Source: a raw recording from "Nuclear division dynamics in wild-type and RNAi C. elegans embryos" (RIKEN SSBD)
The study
A collection of 3D time-lapse DIC recordings of early C. elegans embryos, either wild type or with one gene silenced by RNAi, made to measure nuclear division dynamics.

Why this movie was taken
It is one recording of many, not chosen for what it shows, and may be uneventful. The embryo was filmed after RNAi of dcn-1 (H38K22.2); the collection also has another dcn-1 RNAi embryo and wild-type (N2) embryos. Imaging is label-free DIC, so there is no fluorescent marker and grey levels reflect optical relief, not the amount of any molecule. The six panels are six focal planes of the same embryo, 3.5 µm apart, in reading order; a nucleus can pass from one panel to the next, and the panels must not be counted as six embryos. Scale 0.158 µm per pixel. 180 frames, 40 s apart, from 0 to 119.3 min of recording; time since fertilisation is not recorded. Anterior is not marked. Each frame was shrunk and divided by its median brightness, so overall brightness changes between frames cannot be interpreted. 23 frames are missing from this copy and are black. No treatment is given during filming as far as the record says.

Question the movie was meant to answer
When and where do nuclei divide in this dcn-1 RNAi embryo, and does the timing or arrangement of divisions differ from wild type?

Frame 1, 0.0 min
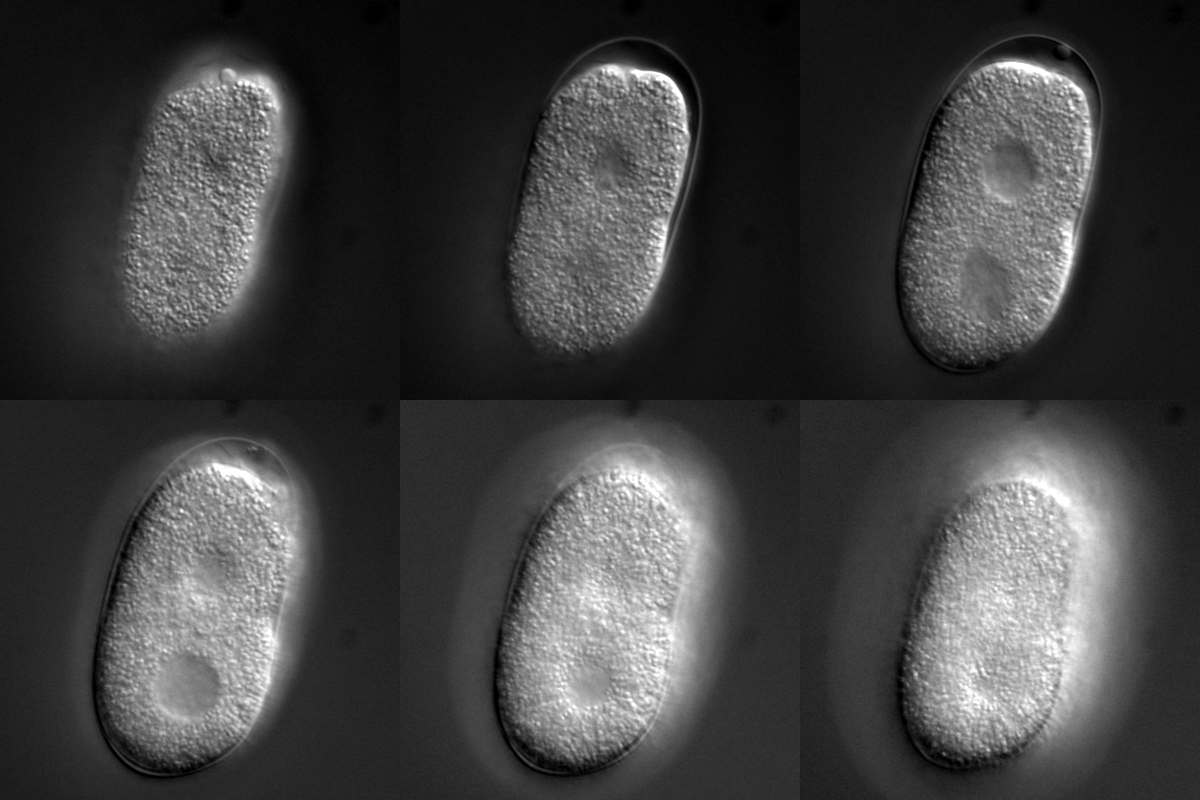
This is an early C. elegans embryo inside its eggshell, seen in six focal planes. Yolk granules give the cytoplasm its grain, and nuclei exclude them, so they appear as smooth discs. Normally the oocyte pronucleus migrates to meet the sperm pronucleus near the posterior, then the pair moves to the centre. The first spindle shifts posteriorly, producing a larger AB and a smaller P1, and AB then divides ahead of P1.

DCN-1 promotes attachment of Nedd8 to cullins. In earlier work, its loss impaired cullin-dependent removal of the meiotic katanin MEI-1, whose persistence severs microtubules and disturbs the first mitotic spindle. The cullin was taken to be CUL-3, though results with another neddylation gene, rfl-1, point to CUL-2 (PMC5068946). The recording can show whether division timing, spindle placement or cleavage suffers here; how far the RNAi depleted DCN-1 is unknown.

The embryo is most likely still one cell, with two large, separate pronuclei in opposite halves and at somewhat different depths. No membrane divides them, and a shallow indentation on one flank fits pseudocleavage, a transient contraction of the actomyosin cortex. A small body resembling a polar body lies at the end nearer one nucleus, so that end is probably anterior and that nucleus maternal. A two-cell embryo with a poorly resolved boundary is less likely; pronuclear meeting would settle it.

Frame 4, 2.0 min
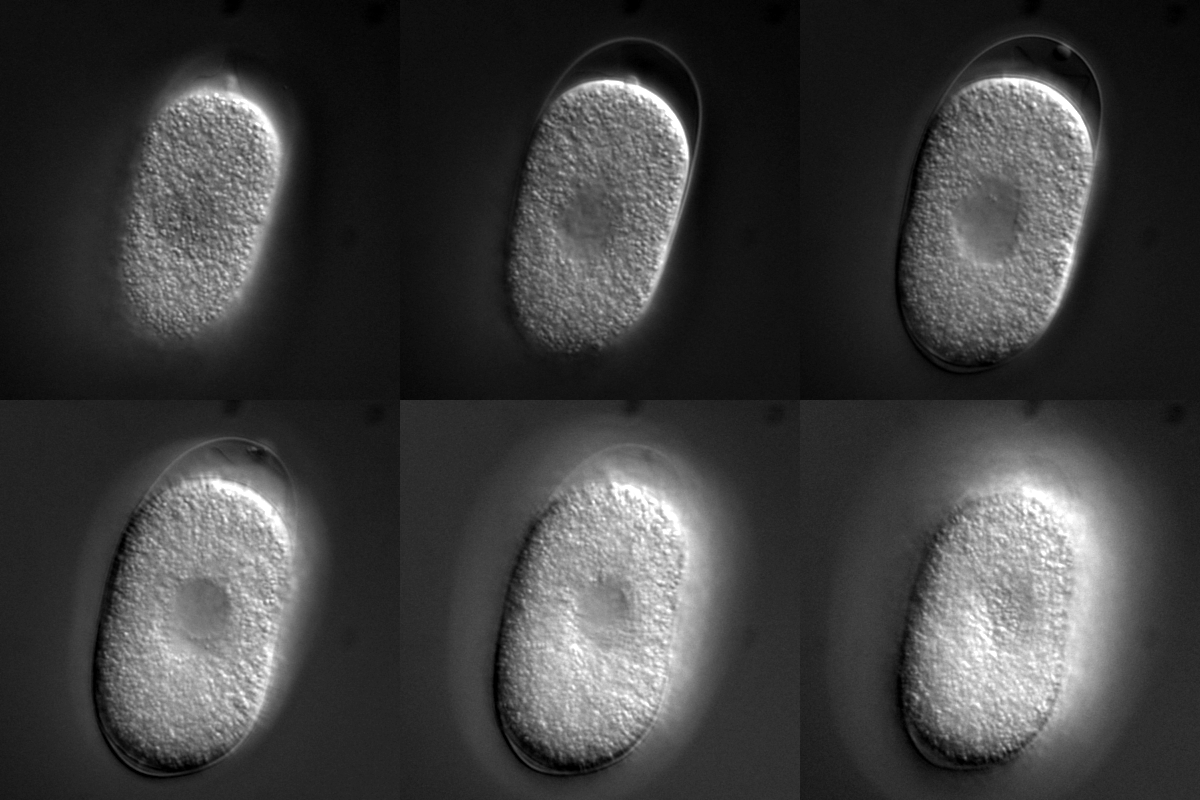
The two pronuclei have met and moved to the cell centre, which confirms that this is a one-cell embryo. By 0.7 min they touch just posterior of the middle, after the presumed maternal pronucleus made a rapid run from the polar-body end while its partner moved much less. This supports calling that end anterior. From other work, dynein pulls the maternal pronucleus along microtubules from the sperm-derived centrosomes.

The joined pair then shifts anteriorly and turns. One pronucleus now occupies the shallower planes and the other the deeper ones, roughly across the long axis. Since centrosomes normally sit at the junction on either side of the pair, this probably brings them toward the long axis, though they are not resolved here.

The pseudocleavage indentation has relaxed and the anterior cortex is smooth and rounded. Microtubule-dependent meeting and centration therefore work despite dcn-1 RNAi; spindle behaviour remains untested, since no spindle is visible yet.

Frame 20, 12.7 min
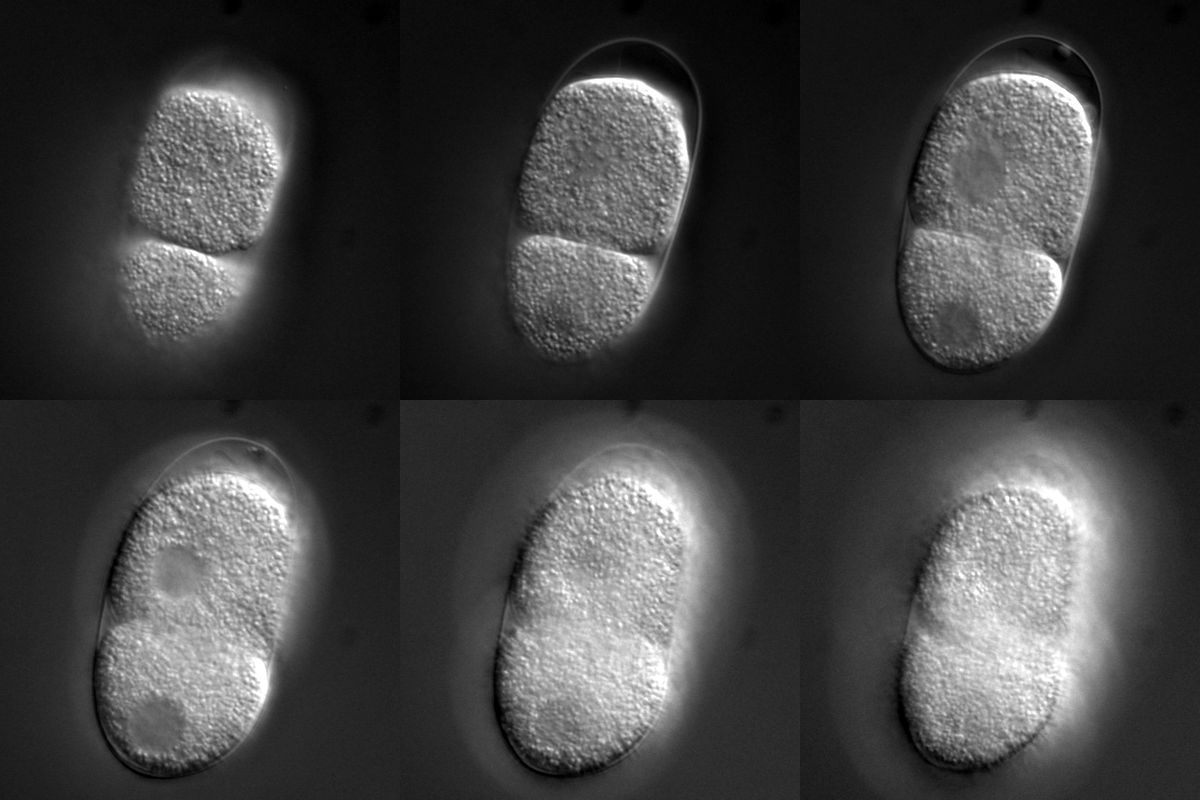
The zygote has completed its first mitosis and divided unequally into a larger anterior AB and a smaller posterior P1. By 4.0 min the pronuclear discs have faded, so their envelopes are breaking down. By 5.3 min a smooth, yolk-poor band lies along the long axis, where spindle microtubules probably exclude granules. This fits the pair having turned before mitosis.

The furrow, normally driven by an actomyosin ring, forms quickly: it is barely indicated at 6.0 min but cuts across the shallow planes by 6.7 min, slightly posterior of the middle. In other embryos, stronger cortical pulling on the posterior spindle pole creates this offset; the pull itself is not resolved here. Nuclei re-form from about 9 min, and by 12.7 min each cell has one rounded nucleus, with P1's lying well toward the posterior end.

The orderly long-axis spindle and stable cleavage argue against severe MEI-1 persistence here. DCN-1 depletion may be weak, or residual neddylation sufficient; modest timing changes require comparison with N2.

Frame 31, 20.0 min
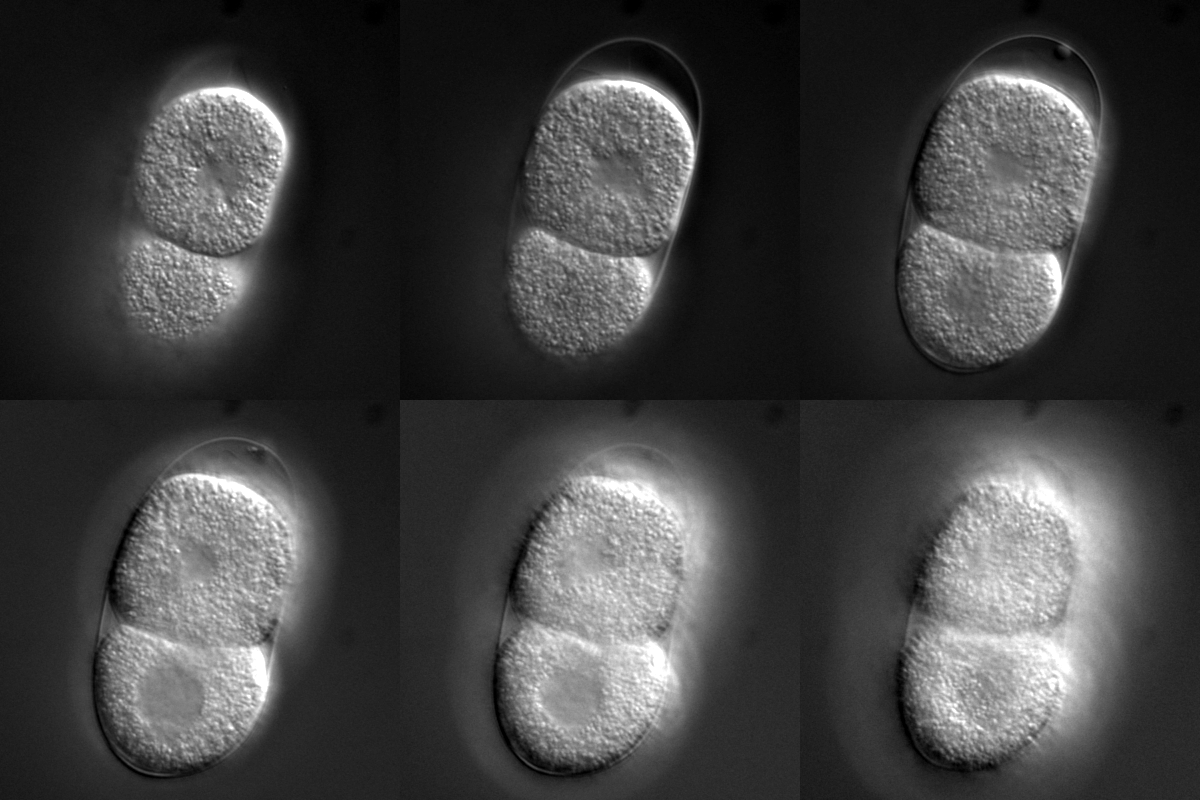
AB has entered mitosis ahead of P1, the usual order in wild type. Its nucleus swelled and moved to the cell centre by about 16 min, was still a clear disc at 17.3 min, shrank and blurred by 18.7 min, and is gone by 20.0 min, so its envelope has broken down. In its place, a yolk-poor zone runs through most of AB's depth at nearly the same position. The spindle probably lies steeply along the viewing axis, across the embryo's long axis as expected for AB.

P1 keeps an intact, enlarged nucleus that has moved from the posterior end toward the cell centre. Smooth patches in planes just above and below it may be centrosomal asters, but their rotation is not resolved. In other embryos, PAR polarity speeds AB through PLK-1 enrichment, while checkpoint activity further delays P1.

AB has also rounded and bulges toward P1. Centration and asynchrony thus survive dcn-1 RNAi; the exact delay awaits P1's envelope breakdown.

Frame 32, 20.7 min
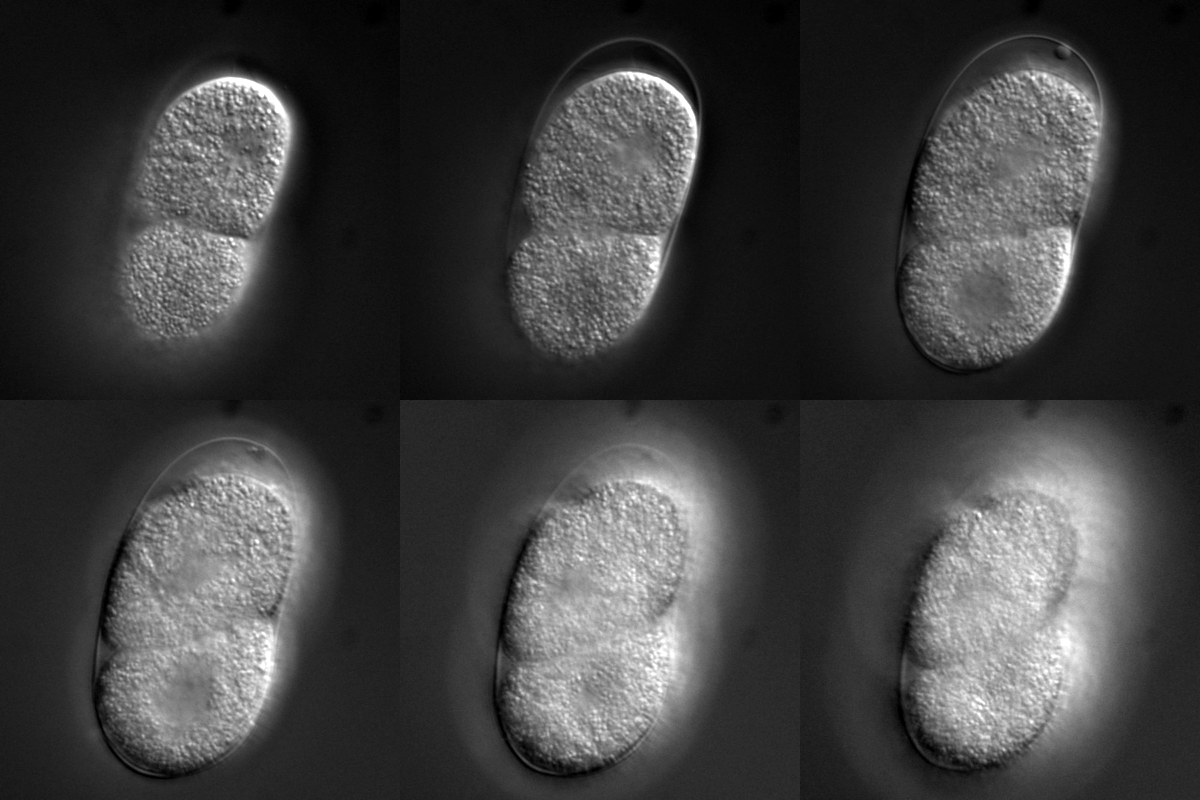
AB has probably entered anaphase, and its spindle is tipping from across the embryo toward the long axis. At 20.0 min, the yolk-poor zone lay at almost the same position through AB's depth. Now its shallow end lies farther anterior and toward one flank, while its deeper end lies posterior and toward the opposite flank. AB's outline shears the same way: its shallow part extends anteriorly as its deep part pushes back beside P1, leaving their boundary oblique.

In other embryos, an elongating AB spindle is skewed because the eggshell confines it. This leaves an anterior ABa and a posterior ABp, which marks the future dorsal side. No furrow crosses AB yet.

P1's nuclear region has shifted to shallower planes, probably displaced by AB. Its rim is blurred, either because it falls between planes or because the envelope is starting to break down. It thus still trails AB, and this dcn-1 RNAi embryo shows no obvious AB spindle defect.

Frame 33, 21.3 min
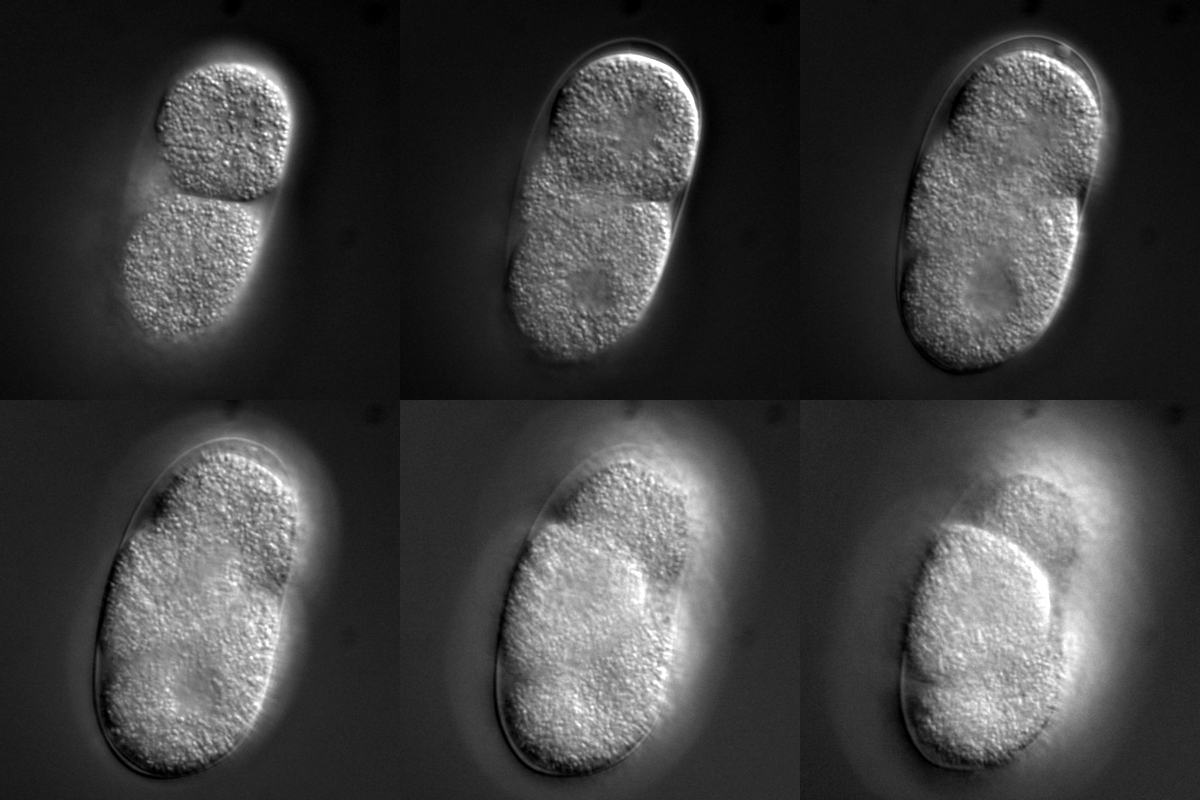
AB is now cleaving: its two future daughters are being pushed apart while the spindle completes its tilt. The shallow half, presumptive ABa, has rounded up and slid into the space at the anterior end. The deep half, presumptive ABp, has moved back over P1. In the deepest planes a curved edge now separates them, with a notch on one flank, but the granular cytoplasm still looks continuous in middle planes, so the furrow is probably incomplete.

This rapid shear supports anaphase elongation inside a confining eggshell, with an actomyosin ring probably driving constriction. P1's shallow part has moved forward against ABa, so ABp's deep side is probably dorsal and P1's shallow side ventral.

P1 has not begun to cleave. Its yolk-poor region persists but its rim is indistinct, so envelope breakdown is possible but unconfirmed. AB's spindle elongation and furrow initiation appear intact despite dcn-1 RNAi.

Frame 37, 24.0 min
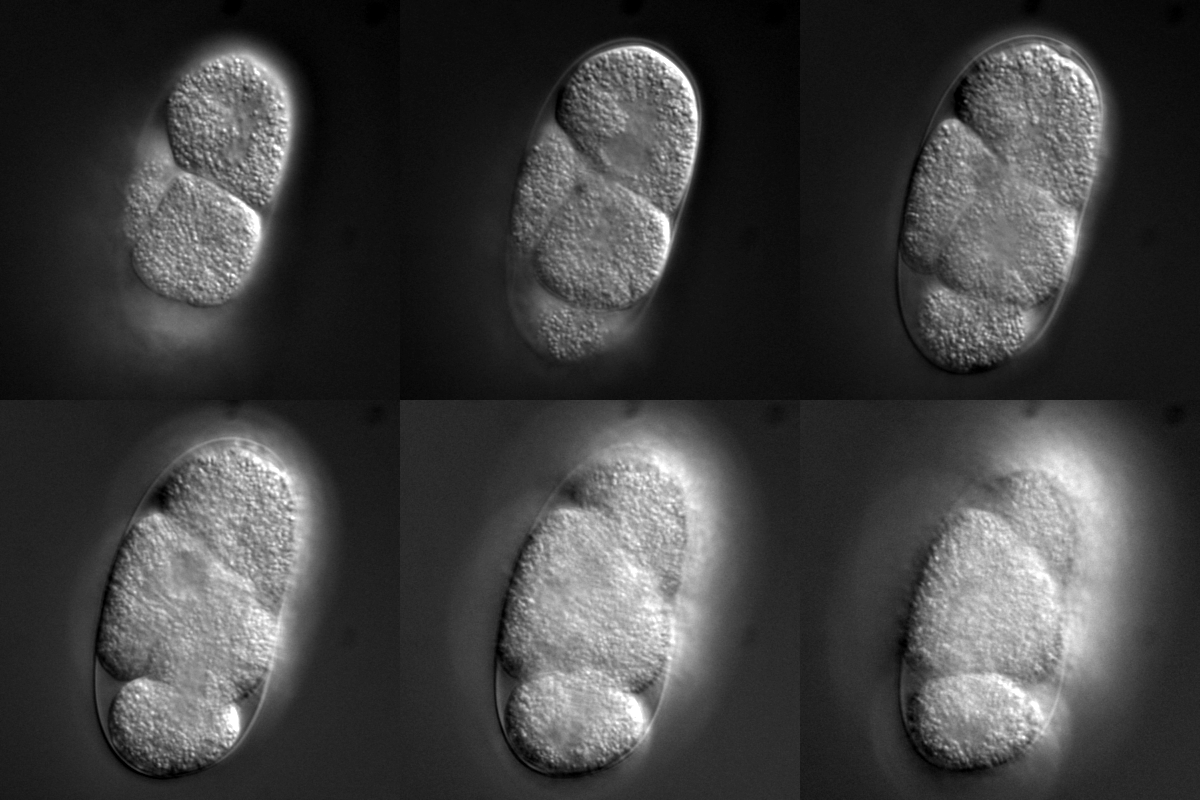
The embryo is reaching the four-cell stage: AB has finished separating into ABa and ABp, and P1 has run through mitosis and is dividing into EMS and P2. At 22.0 min P1's round nuclear region has become an elongated yolk-poor band along the long axis, so its envelope has broken down and its spindle lies lengthwise. The rotation itself was not resolved, but this orientation implies that it worked.

By 23.3 min a furrow pinches off a smaller P2 at the posterior end; its last connection to EMS may still be open in middle planes. P1 furrows about 2 min after AB, a lag similar to wild-type reports.

Small smooth discs on either side of the ABa–ABp boundary are probably daughter nuclei re-forming. ABp lies deep and EMS shallow, supporting the earlier dorsal and ventral assignment, with all four cells in the usual rhomboid arrangement. Spindle orientation and unequal P1 cleavage thus look intact despite dcn-1 RNAi.

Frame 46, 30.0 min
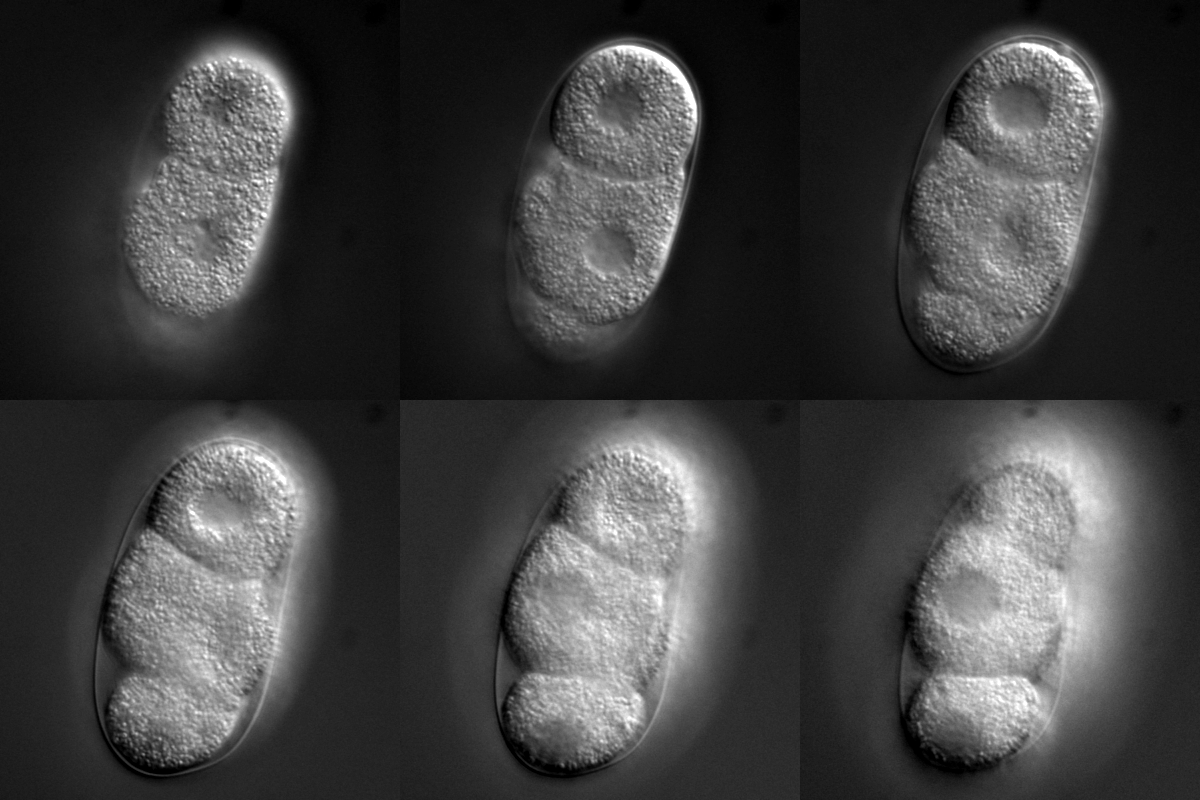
The embryo has completed the four-cell stage and is in interphase, with nuclei swelling and cells spreading against each other. ABa's small post-mitotic nucleus grows into a large disc and moves from the shallowest planes into the middle of its cell. ABp's is distinct by 25.3 min, then shifts to the deepest planes by 28.0 min. EMS's nucleus appears around 26 min, enlarges and moves shallower, remaining smaller than ABa's, as expected from its later division. P2 shows only a faint smooth patch in deep planes, probably its nucleus.

ABp's wedge between ABa and EMS retreats from the shallow planes, strengthening the deep-dorsal assignment. Rounded furrow edges flatten into broad contacts, probably through cortical relaxation and cadherin adhesion. ABp and P2 now meet broadly, the contact through which P2 normally signals to ABp via Notch; signalling is not visible here.

ABa, ABp and EMS retain visible nuclei, so the next mitotic wave has not begun there. Nuclear re-formation and cell packing look intact despite dcn-1 RNAi.

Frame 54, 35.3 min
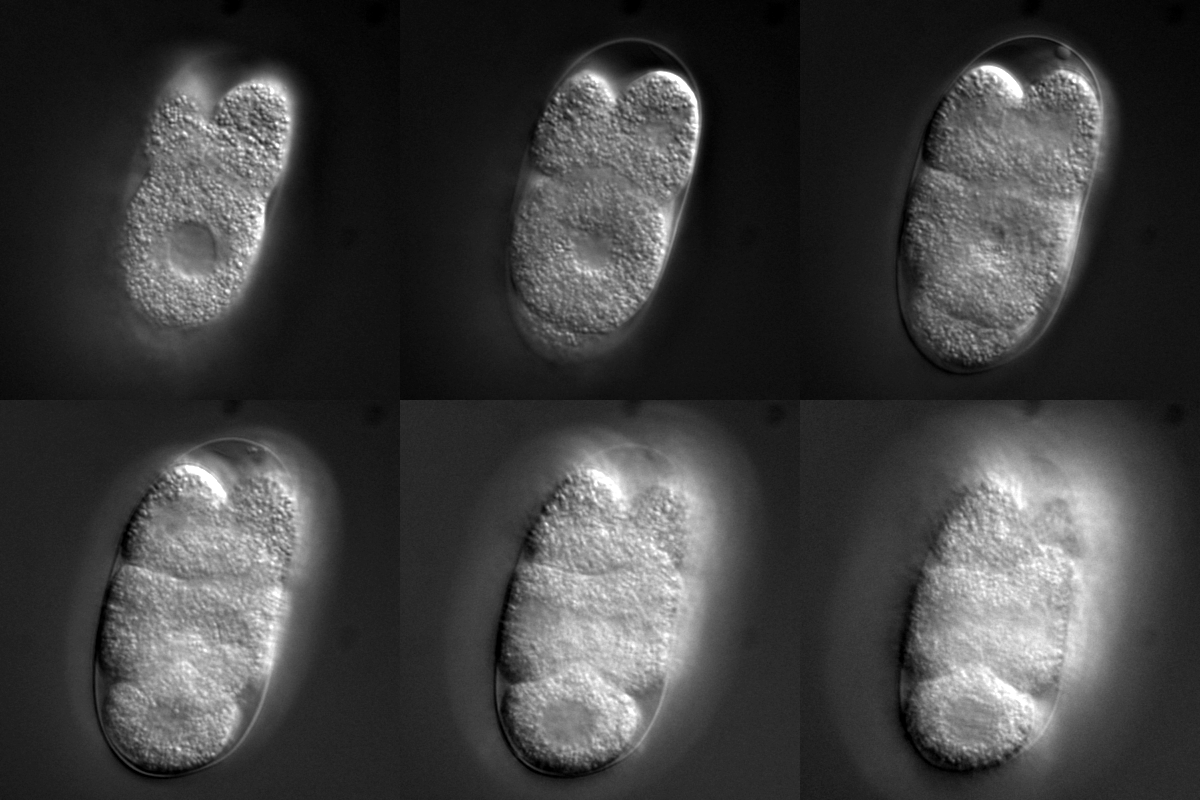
The two AB daughters have entered mitosis together, ahead of EMS and P2, and ABa is already cleaving. ABa's nucleus is still a disc at 32.0 min and blurs by 33.3 min, so its envelope is probably breaking down then. By 35.3 min a deep furrow enters from the anterior pole, with smooth patches in both lobes, probably around the separating spindle poles or chromosomes. ABp's nucleus fades over the same period, and yolk-poor bands now cross the cell in deep planes, consistent with a transverse spindle in or near anaphase; its furrow is not clear.

Both divisions run across the long axis, roughly left-right if EMS is ventral, as in wild type. ABa cleaves about 14 min after AB, near typical reports, though matched N2 timing is needed.

EMS's nucleus has moved toward the ventral surface and enlarged; P2's has enlarged and become central. Both remain intact, so lineage-specific asynchrony persists despite dcn-1 RNAi.

